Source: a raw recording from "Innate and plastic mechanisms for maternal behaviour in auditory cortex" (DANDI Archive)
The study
The authors imaged calcium in excitatory or inhibitory neurons of the auditory cortex of female mice while playing pure tones, recorded pup calls, or calls morphed in tempo. Virgin females can learn to retrieve isolated pups while co-housed with a mother and litter; the study asks how much of the cortex's sensitivity to pup calls is innate and how experience and oxytocin shape it.

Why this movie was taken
It is one of many recordings made at successive stages (naive baseline, 24 h before first retrieval, first retrieval, 24 h after). This C57BL/6 virgin, tested for retrieval every 12 hours, had just begun to retrieve. Pure tones in half-octave steps were played; sound times are not stored. In vivo two-photon imaging of a calcium indicator (type not recorded) in inhibitory neurons; cells brighten as calcium rises with firing. One grey panel, about 3.9 frames per second, 0 to 59.14 s, an excerpt (raw frames 207-440 of 1450). Running mean of 3 frames (0.8 s), light smoothing, fixed contrast; brief events are blurred. Motion and bleaching are not corrected. Scale not recorded; the picture may be rotated or mirrored. The excerpt was not chosen for its content and may be uneventful.

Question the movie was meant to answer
Do inhibitory neurons change in brightness during a period of tone playback, and if so which cells, when, and separately or together?

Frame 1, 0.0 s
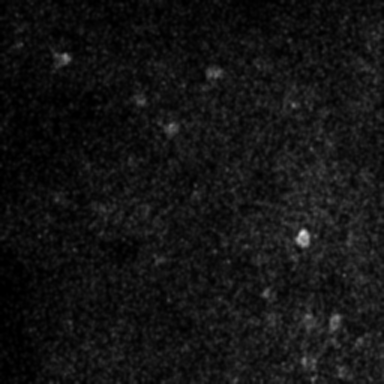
The scene is a patch of auditory cortex in an awake or lightly restrained mouse (the state is not given), where only inhibitory neurons carry the calcium indicator. Such cells are a minority in mouse cortex, roughly a fifth or less of neurons, which fits the dozen or so scattered somata here. The dim, grainy neuropil between them comes from the fine dendrites and axons of labelled interneurons, many with somata outside this plane; the excitatory cells are unlabelled and dark. When an inhibitory neuron fires, voltage-gated channels admit calcium, the indicator brightens, and pumps and buffers then clear the calcium over about a second or more. In other work, tones drive these cells through thalamic and local excitatory input, and the GABA they release shapes how sharply and how long neighbouring pyramidal cells respond. The recording asks which interneurons respond to tones, alone or together, just as this virgin has begun retrieving pups.

At the start, one soma far outshines the rest, with a slightly darker centre suggesting indicator kept out of the nucleus. It may be caught mid-transient, or fire tonically, or simply hold more indicator; one frame cannot separate these. A loose cluster beyond it and four cells on the opposite side are only faintly lit, consistent with low calcium or weak expression, so no population-wide activation is evident.

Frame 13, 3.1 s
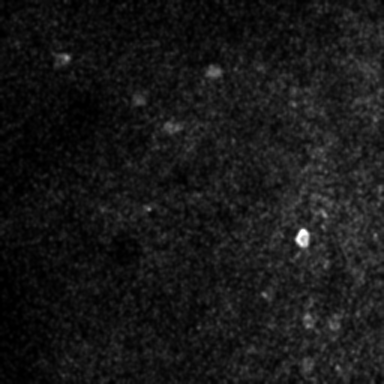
Calcium rises across the whole field near the end of this interval, in the fine processes of the labelled interneurons and in the brightest soma together. That soma holds a fairly steady, raised level, dips slightly at 2.0 s, then brightens from about 2.6 s and is clearly stronger at 3.1 s. The plateau makes a high resting signal (strong expression or ongoing firing) more likely than a decaying transient at the start. The rim gains most while the centre stays darker, as expected if calcium is reported mainly by indicator in the cytoplasm.

The neuropil starts to brighten within the same half second, by roughly a third around the brightest cell and a fifth or more around the distant four, so the input reaches tissue far beyond one cell. Such a wide signal fits synaptic and spike-driven calcium in many dendrites and axons. In visual cortex, too, neuropil responds more reliably than single somata and coherently over at least 200 µm [PMC5519560]. The pair and most of the distant somata show little rise of their own, so somatic recruitment is selective. A tone could be the trigger, but sound times are not stored, and spontaneous or movement-related input remains possible.

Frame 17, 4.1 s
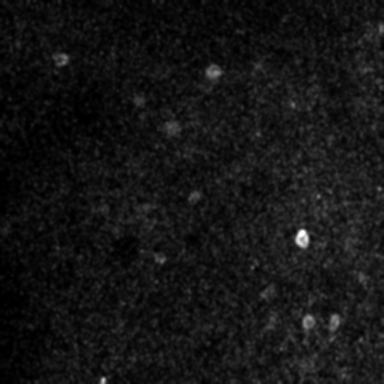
The field-wide calcium rise in the interneuron processes peaks at about 3.3 s and is largely cleared by 4.1 s, while a few somata brighten after it. The neuropil reaches roughly 1.4 times its earlier level near the brightest cell and returns almost to rest within a second, as a brief volley of input followed by calcium clearance in thin processes would do. Both cells of the pair then strengthen modestly, and two small mid-field somata emerge by 4.1 s. A modest, delayed calcium rise explains these gains, perhaps because somatic indicator follows firing more slowly.

The brightest interneuron stays near its new level with only a slight dip, so its calcium outlasts that of the neuropil, as expected for a thicker compartment or continued firing. One of the distant four fades by 4.1 s while the others change little.

Some faint cells seem to change outline, but few photons come from them and the field holds its position to within a fraction of a soma's width. A small focus shift could add to single changes; it would not readily make neuropil swell and recede across the entire field.

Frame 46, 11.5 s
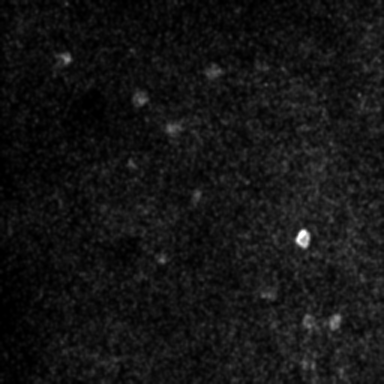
The brightest interneuron clears its calcium, the brain then shifts briefly, and a second wave of activity follows. The soma fades gradually from 4.6 to 7.2 s while its neighbours hold, which fits clearance after firing. At 7.7–8.2 s it and the pair's farther cell blur and dim further as the field jogs sideways by a small fraction of a soma's width, the largest movement so far; this last dip is probably motion.

By 8.7 s the brightest cell is bright again, dips at 9.7 s, and rises once more from 10.2 s to stay high through 11.5 s. The neuropil brightens modestly with both rises, so renewed firing on shared input is likelier than refocusing alone. With the second rise, the pair's farther cell roughly doubles its signal by 10.8 s while its partner stays flat, a probable firing burst, and it is dimmer again by 11.5 s. One of the distant four also gains steadily, roughly doubling from 7.7 to 10.8 s. Another weakens over part of this time, which could reflect lower firing or small depth changes. The quick return of the brightest cell supports a high resting signal or frequent firing.

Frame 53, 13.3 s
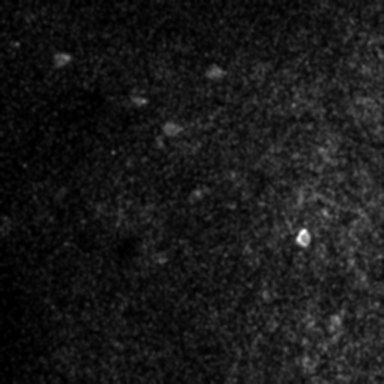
Calcium rises again in the fine processes of labelled interneurons across the field, before most somata join. The neuropil stays dim through 12.8 s, starts to brighten at 13.1 s and is clearly stronger at 13.3 s, with thread-like processes near the brightest soma and a grainy glow reaching past the pair. The gain is largest there, by nearly half, but the tissue around the distant four brightens by about a fifth as well, so the change is graded rather than local. Tone-driven, movement-related or spontaneous input could recruit many dendrites and axons at once, including those of cells outside this plane.

The brightest interneuron does not join in at this stage. It reaches a small maximum at 12.3 s, then dims as its rim thins around a darker centre, so its calcium falls while that of the surrounding processes rises. The pair only looks less crisp against the brighter surround, and a small mid-field soma fades. The glow resembles that at 3.1–3.3 s, with little sideways movement, which favours neuropil activity over a change of depth, although a small focus shift could contribute to the somatic dimming.

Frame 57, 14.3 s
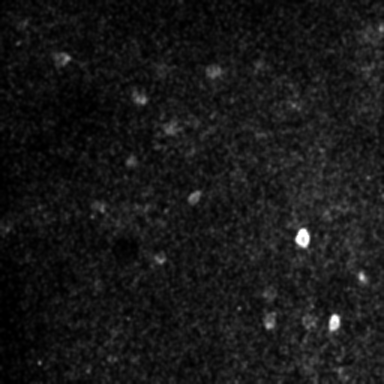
The wave of neuropil activity is followed, within about half a second to a second, by calcium rises in many interneuron somata at once. The neuropil peaks at 13.6 s, at about 1.6 times its earlier level, and has mostly faded by 14.3 s. As it fades, the farther cell of the pair doubles in brightness, the small soma near the tissue edge and another beside the pair light up, and mid-field somata emerge. The brightest interneuron, still dim at 13.6 s, climbs steeply, its thick rim closing around a small dark centre. One of the distant four gains too.

The nearer cell of the pair, directly between brightening neighbours, stays flat, as does the outermost of the distant four. A change of depth should have altered these cells as well, and few cells lose signal in exchange. Coordinated firing of a subset of interneurons therefore explains the sequence better than motion, with a small sideways jog of the field possibly adding to it. The delay may mean that input arrives in dendrites and axons first, or simply that somatic calcium builds up more slowly; the 0.8 s averaging blurs the exact lag.

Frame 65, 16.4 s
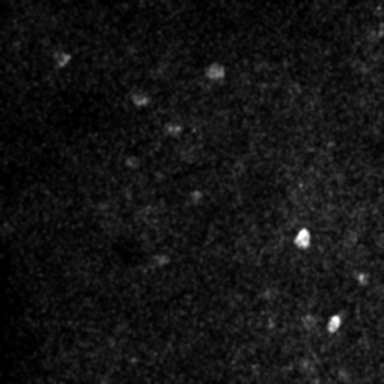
The interneurons recruited together now clear their calcium together, at different speeds. The far cell of the pair brightens until its centre fills in at 14.6–15.1 s, then dims gradually and turns mottled by 16.4 s, still about twice its resting level. The soma near the tissue edge, the small soma beside the pair and the mid-field cells peak with it at about 14.8–15.4 s. The small soma beside the pair is back to rest by 16.4 s and the mid-field cells have lost most of their gain. This shared rise and fall supports a common burst of input at 14.3 s, although the cells differ in size of response, and the nearer pair cell remains flat.

One of the distant four keeps gaining until about 15.4–16 s, a later response than the rest, so timing also differs between cells. The brightest interneuron falls only slightly and its body becomes patchy by 16.4 s, as slow clearance, ongoing firing or a slight focus change would give. Thread-like processes appear near the cluster at 16.4 s without a general neuropil glow.

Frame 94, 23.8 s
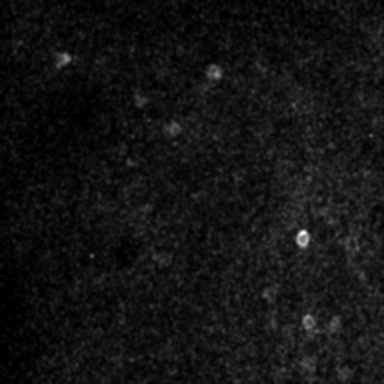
Several interneurons fire a second, smaller shared burst, then the cluster clears its calcium. The pair's far cell falls to a dimmer ring at 17.7 s, still above rest, fills in intensely again at 18.9 s, and has largely dimmed by 20.0 s. Its outline and position hardly change, so calcium entry followed by clearance over about a second fits well. The brightest interneuron climbs from 16.9 s to a peak near 18.4 s, the soma near the tissue edge brightens, one of the distant four nearly doubles and another gains, with a faint neuropil rise. These simultaneous gains make common drive likelier than a private burst, on the pattern of 14.3 s but weaker.

The brightest interneuron then loses calcium steadily, to a thin ring by 22.0–22.5 s, while the edge soma fades away. It rebounds within a second to a smaller peak at about 23.3 s, probably from new firing, with a slight neuropil rise, and is already falling by 23.8 s. The pair reverses rank because its nearer cell now gains modestly while the far cell rests at baseline. No steady depth drift is needed to explain these changes, although small focus effects remain possible.

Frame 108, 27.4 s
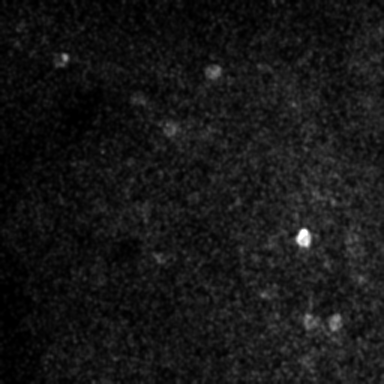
The brightest interneuron probably fires a strong burst at the end of this interval, as calcium rises across the neuropil again. Before that it stays at a moderate level, blurring briefly at 24.3 s as the field jogs sideways, and sinks slowly to 26.6 s, consistent with clearance. The nearer cell of the pair has a weak transient of its own at about 24.6–25.1 s, while the earlier bursting far cell only flickers at 25 s and falls back. From 27.1 s the brightest cell rises, and by 27.4 s its centre nearly fills in, with little change in position or outline. Rapid calcium entry fits this speed, and light from strongly lit cytoplasm above and below the nucleus could mask the dark centre.

The gain is not private. Neuropil brightens across the field from about 27.1 s, in step with this soma rather than ahead of it as at 13.3–14.3 s. A thread-like process appears beside the pair, and the far pair cell begins to strengthen. The distant four barely change yet. This looks like the start of another widespread input, tone-driven or spontaneous, with the brightest cell among the first to respond.

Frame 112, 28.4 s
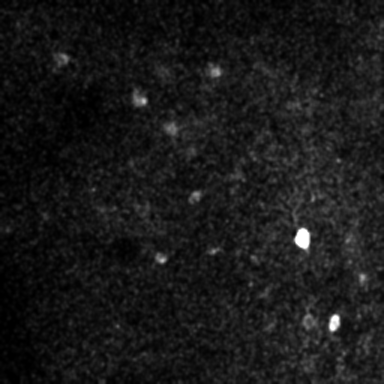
Interneurons across the field fire together here, the broadest activation so far. The brightest cell fills in completely by 27.6 s and stays at the display limit through 28.4 s, so its true peak and any early decay are hidden. The pair's far cell follows slightly later, climbing steeply to its strongest level at about 28.2–28.4 s. Mid-field somata roughly double and the soma near the tissue edge brightens. One of the distant four more than doubles, the first strong response there, so the input is not confined to the cluster. The nearer pair cell stays as a dim ring and the outermost of the distant four does not change, which argues against a mere change of depth and shows that recruitment remains selective.

The neuropil holds at a raised plateau, about 1.5 times rest, for the whole second instead of fading at once as at 3.3 and 13.6 s, so its input is prolonged or repeated. A forked dendrite stands out from the brightest cell by 28.2 s, probably because calcium has risen in it too, although a small movement into the plane could help. Whether a tone or the animal's own movement provides the drive cannot be told.

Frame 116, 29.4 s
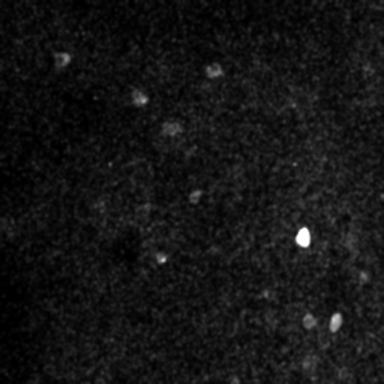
The recruited interneurons begin to clear their calcium, while the brightest cell stays heavily loaded. The pair's bursting cell dims steadily from near the display limit at 28.4 s to a moderate, evenly filled oval at 29.4 s, a decay like those after its earlier bursts. The soma near the tissue edge fades with it. The mid-field somata and the strongly responding cell of the distant four decline more slowly, having peaked a little later, at about 28.4–28.9 s. The nearer pair cell, which never joined, holds steady, so the losses follow the cells that gained.

The neuropil leaves its plateau after 28.9 s and loses most of its extra signal by 29.4 s, faster than any soma. The forked dendrite of the brightest cell is nearly gone by 28.7 s. Thin processes, with more membrane per volume, clear calcium sooner, which explains both without a change of depth.

The brightest interneuron shows no such decay. Its soma remains at the limit two seconds after its rise and shrinks only slightly, so either firing continues or clearance is hidden by clipping; the clipped signal cannot separate them yet.

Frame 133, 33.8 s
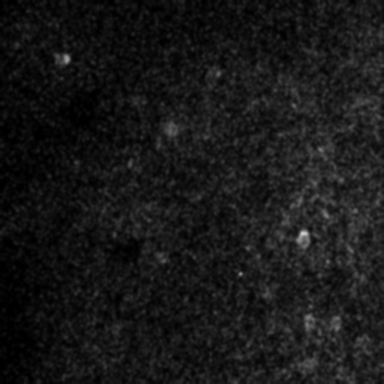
The brightest interneuron finally clears its calcium, which supports the 27.4 s rise as a real firing burst. Most of its filled soma drops below the display limit by 30.2 s and fades to a rim around a dark nucleus by about 31.7 s, with position and outline nearly unchanged. The steady fall over about 2 s is what calcium clearance predicts; the later start than in its neighbour suggests longer firing or a larger load hidden by clipping. The pair's bursting cell also keeps falling, and by 31.7 s is a faint ring like its partner, which changes little.

The responding cell of the distant four and the mid-field somata decline in parallel, and that distant cell is hardly visible by 33 s, so the whole recruited group returns to rest.

Between 33.5 and 33.8 s the neuropil lights up again with thread-like processes, by about 40% around the brightest cell and nearly as much around the distant four, while no soma joins. This repeats the start of the 13.3 s event and is best read as a new field-wide calcium rise in interneuron processes. Another of the distant four fades from 33 s, which could reflect suppression of that cell or a small depth change.

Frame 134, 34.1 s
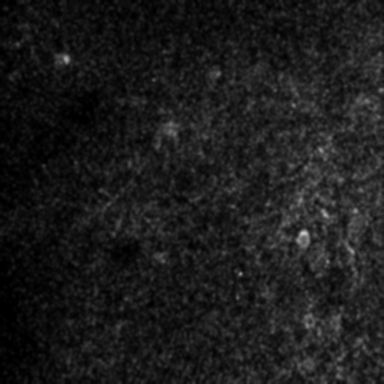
The calcium rise in the interneurons' fine processes grows quickly and spreads over the whole field, the strongest neuropil event so far. Its signal is now well over half above the level a second earlier, around the cluster and around the distant four alike. A thin, probably dendritic process beside the brightest interneuron becomes a clear bright thread, and faint threads emerge in mid-field, far from the cluster. Dendrites and axons filling with calcium together would light up in this way, including those of cells whose somata lie outside the plane. A broad, pale oval next to the bright thread may be a weakly loaded or out-of-focus soma.

The somata do not yet join. The brightest interneuron is a rim around a darker centre with no overall gain. The pair's nearer cell shows as a small ring, while the far cell, which burst earlier, blurs into the brighter surround, and one of the distant four stays faint. Processes active while somata lag is the order seen at 13.3–14.3 s. Axial motion could contribute to the fainter somata, but it would not readily raise the neuropil so evenly, and the field barely shifts sideways.

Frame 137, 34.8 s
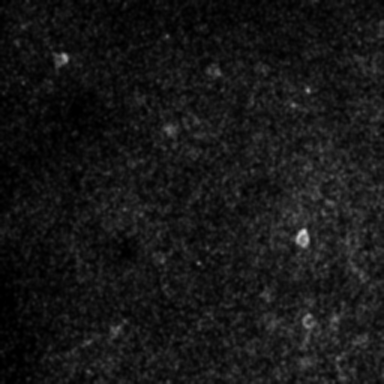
The field-wide calcium rise in interneuron processes peaks at about 34.3 s and clears quickly, and the brightest soma begins to respond as it fades. More than half of the extra neuropil signal is gone by 34.8 s, along with the bright dendrite-like thread, the pale oval beside it and the mid-field threads, a fall within half a second that suits rapid clearance from thin processes. A different process, with a small body at its end, appears far from the cluster at 34.3 s and outlasts the others, so individual processes differ in timing; a slight depth change could also expose it.

The brightest interneuron sharpens into a teardrop-shaped rim around a dark nucleus, its point probably the base of a dendrite, and gains about a fifth. The pair's nearer cell stands out as an open ring trailing a faint process, while the far cell, which burst earlier, stays faint. No strong somatic burst is evident yet. Neuropil first and soma afterwards is the order of 13.3–14.3 s, so these may be the same kind of event. Movement-linked input remains as possible as a tone.

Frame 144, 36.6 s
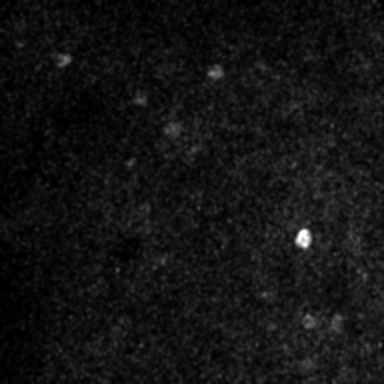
The brightest interneuron probably fires a new burst, following the neuropil event of 34.3 s by about a second or more. Its rim brightens from 35.1 s, reaches the display limit by about 35.8 s, and its dark nucleus shrinks to a small pit. The teardrop outline persists through this climb, and the neuropil is by now near rest, so calcium entry explains the gain better than motion. The rise over about a second could reflect sustained or repeated spiking, although averaging may stretch it. By 36.4–36.6 s the soma is rounder and slightly mottled as the field begins a small sideways jog.

Few cells share this burst strongly. The nearer cell of the pair gains by more than half until about 36.1 s and then fades, a probable weak transient, whereas the far cell, which burst at 28 s, stays at rest. Two of the distant four recover from the low levels of 33–34 s, perhaps through renewed firing, though neither stands out. The same kind of neuropil input thus recruits a different, smaller set of somata than at 14.3 s. The far process seen at 34.3 s fades by 35.8 s.

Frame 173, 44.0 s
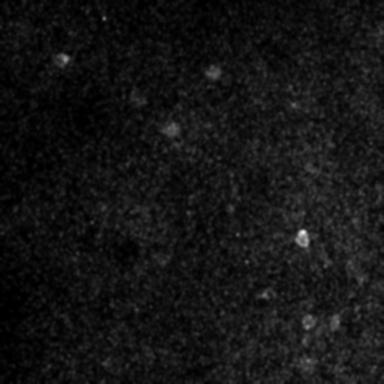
The brightest interneuron clears the calcium from its burst, and no comparably strong burst replaces it. A brief dip at about 37 s coincides with a sideways jog of the field; the rim is near the display limit again at 37.9 s around a reopened dark nucleus, then falls steeply to a moderate ring by 39.2 s and a little lower by 40.5 s. Its position and teardrop shape are largely kept, so the decay supports the 36.6 s reading of a real burst. It settles at its lowest level so far, still slightly above its neighbours, consistent with the high resting signal proposed earlier.

Afterwards its signal only fluctuates, blurred and weaker at 42.8 s as the field shifts again, crisper at 44.0 s. The nearer cell of the pair is the more active one here: it nearly doubles by about 39.4 s and again around 41.5 s, while the far cell, which burst earlier, stays at rest at 39 s and rises only slightly with the second. Its ring remains well formed through both, so these are probably weak transients of one cell. The distant four show no common recruitment, and the neuropil stays close to rest apart from a slight rise near 43.5 s.

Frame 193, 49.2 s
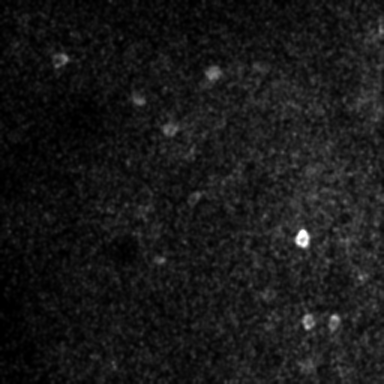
Three interneurons of the cluster fire in sequence, the pair first and the brightest cell about a second later. From 46.1 s both cells of the pair rise together. The one farther from the brightest interneuron jumps to the display limit by 46.6–46.8 s, and the nearer one roughly doubles. A small soma beside them gains briefly too. Their outlines are kept, so calcium entry fits better than refocusing, even though the cells had looked blurred just before, at 45.8 s. The far cell dims clearly by 48.4 s and is a faint ring by 49.2 s, while the nearer one stays raised for more than 2 s, so it either fires longer or clears more slowly.

The brightest interneuron is only moderate at 46.6 s, then climbs to the limit by about 48.1 s and holds there, its nucleus reduced to a small dark pit within a stable teardrop outline. Two of the distant four gain gradually on a similar schedule. The staggered starts point to different inputs or different integration times rather than one synchronous volley, though tone timing is unknown. The neuropil rises only slightly during these bursts, then begins to glow across the field from 48.9 s.

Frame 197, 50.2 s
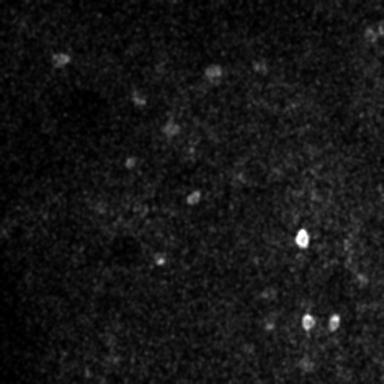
A field-wide calcium rise in the interneurons' processes peaks and fades, and several somata brighten in its wake. The neuropil reaches about 1.3–1.5 times rest at 49.4 s and is nearly back by 50.2 s. Small mid-field somata emerge between 49.4 and 50.2 s, three of them gaining by a third to more than a half, one closing into a clear ring. The nearer cell of the pair strengthens by more than a third from 49.2 s, and its partner, still falling from its last burst until 49.4 s, turns upward late, with a bright cap by 50.2 s. Their outlines change little, so firing explains these gains better than focus.

Neuropil first and somata half a second to a second later is the order of 13.3–14.3 s, and the mid-field cells respond again, so the event probably recruits an overlapping group. The distant four do not follow: two brighten only with the glow around them and the others fade slightly.

The brightest interneuron has now held near the display limit for almost 2 s with only a small nuclear pit. Continued firing or clearance hidden by clipping would both explain this.

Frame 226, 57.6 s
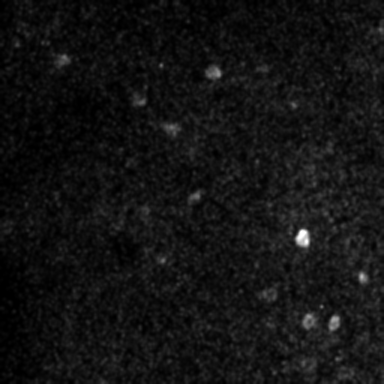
Interneurons across most of the field fire in overlapping bursts, a shared activation as broad as that at 28.4 s. After a lull at 52–52.5 s, the pair cell farther from the brightest interneuron jumps from a dim ring to the display limit by 53.5–53.8 s, and the small soma near the tissue edge more than doubles with it. The nearer pair cell gains by about half. The brightest cell's nuclear pit fills in by about 54.5 s, so more calcium probably enters on top of its existing load. The mid-field somata also nearly double and a cell cut by the border of the view lights up. Two of the distant four rise more slowly, by a third or more, and peak between 54.8 and 56.6 s; the other two hardly change.

The outlines are largely kept and few cells dim in exchange, so common input, including a tone, explains the overlap better than refocusing. The neuropil rises only slightly, unlike at 13.6 s, so strong somatic firing does not always need a large neuropil wave.

The cells then clear calcium at different times. The far pair cell falls to a dim ring by 57.6 s, the edge soma fades later and less, and the brightest cell dims and turns mottled only by 57.6 s.

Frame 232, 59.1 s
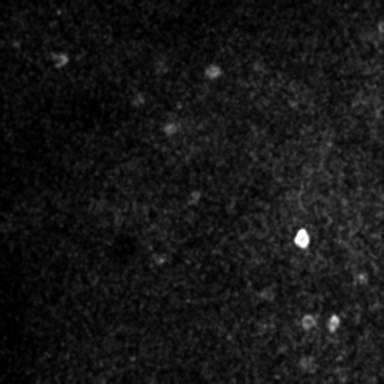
The brightest interneuron probably fires again before clearing its earlier load. It dips to a patchy soma at 57.9 s, just after a small sideways jog of the field, and resolves into a rim around a dark nucleus by 58.1–58.4 s. The rim then thickens to the display limit, and the nucleus shrinks to a small pale pit by 59.1 s. The first step may be partly a recovery from motion; the later filling-in, within a fairly stable outline, fits renewed calcium entry better.

The far pair cell gains modestly at one end by 58.9–59.1 s, its partner thins to a dim ring, and the edge soma keeps fading, as clearance predicts, so shared somatic activation is not evident. Among the distant four, one looks hooked and others soften, with no common gain.

At 58.9–59.1 s the neuropil begins to glow, most around the brightest cell, where thread-like processes appear, and faintly elsewhere. This resembles the first moments of the calcium rises in processes at 13.3 and 33.8 s. The excerpt ends before its peak, so its size and any somatic response remain unknown.

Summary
Inhibitory interneurons in this auditory cortex raise their calcium when they fire, then clear it over a second or more; the GABA they release would restrain neighbouring cells, whose activity is not imaged here. Two kinds of activity appear. First, calcium rises briefly in the fine processes of interneurons over the whole field, at about 3.3, 13.6, 27.5–28.9, 34.3 and 49.4 s, by roughly 20–90%, with smaller rises between and a new one starting at 59 s. Second, subsets of somata fire, often about a second after such a neuropil rise. The brightest interneuron keeps a high resting signal and bursts repeatedly, most strongly at 14.3–18.4, 27.4–29.4, 35–36.6 and 47.4–57 s. The far cell of the pair bursts at about 10.8, 14.8, 18.9, 28.2, 46.8 and 53.5–55 s. The nearer pair cell is quiet at first, has weak transients at about 25, 36, 39 and 41 s, and is strongly raised from 46.3 s. The tissue also jogs slightly sideways, most at 8.2, 24.3, 37 and 43 s, which blurs cells briefly; no lasting change of depth was evident.

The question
Yes: inhibitory neurons change, both separately and together. The broadest shared activations are at 14.3–15.4, 28.4 and 53.5–55 s, when the brightest cell, the far pair cell, the edge soma, mid-field somata and one or two of the distant four rise together. The outermost of the distant four stays steady, and the nearer pair cell joins only the last. Activity is more separate at 10.8 s (far pair cell), 36 s (brightest cell, weakly the nearer pair cell) and 39 s (nearer pair cell), and staggered at 46.6–48.4 s. Whether tones are the cause cannot be shown directly because sound times are missing. Indirectly, the neuropil rises favour a rhythm of 20 frames (5.1 s). Two other mice hearing pure tones show the same period at the same position in their recordings, whereas this mouse hearing pup calls does not. That suggests, without proving, that the neuropil follows the tone schedule; the rise at 27 s falls off this rhythm. Individual somata show no clear lock to it. Clipping and motion limit weaker events and exact timing.

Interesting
1. Neuropil appears to follow a 5.1 s playback-like rhythm, while single somata respond only sometimes. In visual cortex, neuropil responses are also more reliable than somatic ones [PMC5519560]. Confidence is moderate that tones drive the neuropil; sound-evoked movement could contribute. Aligning all 1450 frames to stored tone times and filming the animal's movement would test it.

2. Somata tend to follow the neuropil by about 0.8–1.3 s, and different subsets follow each time. Tone frequency, different tuning or slower somatic calcium could explain this. Confidence is moderate for the lag, low for its cause. Faster imaging with known tones, and electrophysiology, would separate them.

3. The brightest interneuron stays raised for seconds (27.6–29.4 s, and most of 47.6–59 s). It could be a tonically active subtype, or simply hold more indicator. Confidence is moderate for sustained firing, low for subtype. Targeted cell-attached recording and later staining for parvalbumin, somatostatin and VIP would test this.

4. One of the distant four dims around 33–34 s as the neuropil lights up. Suppression by other interneurons is possible, but so is a small depth change. Confidence is low. Volumetric imaging with a calcium-independent marker would decide.

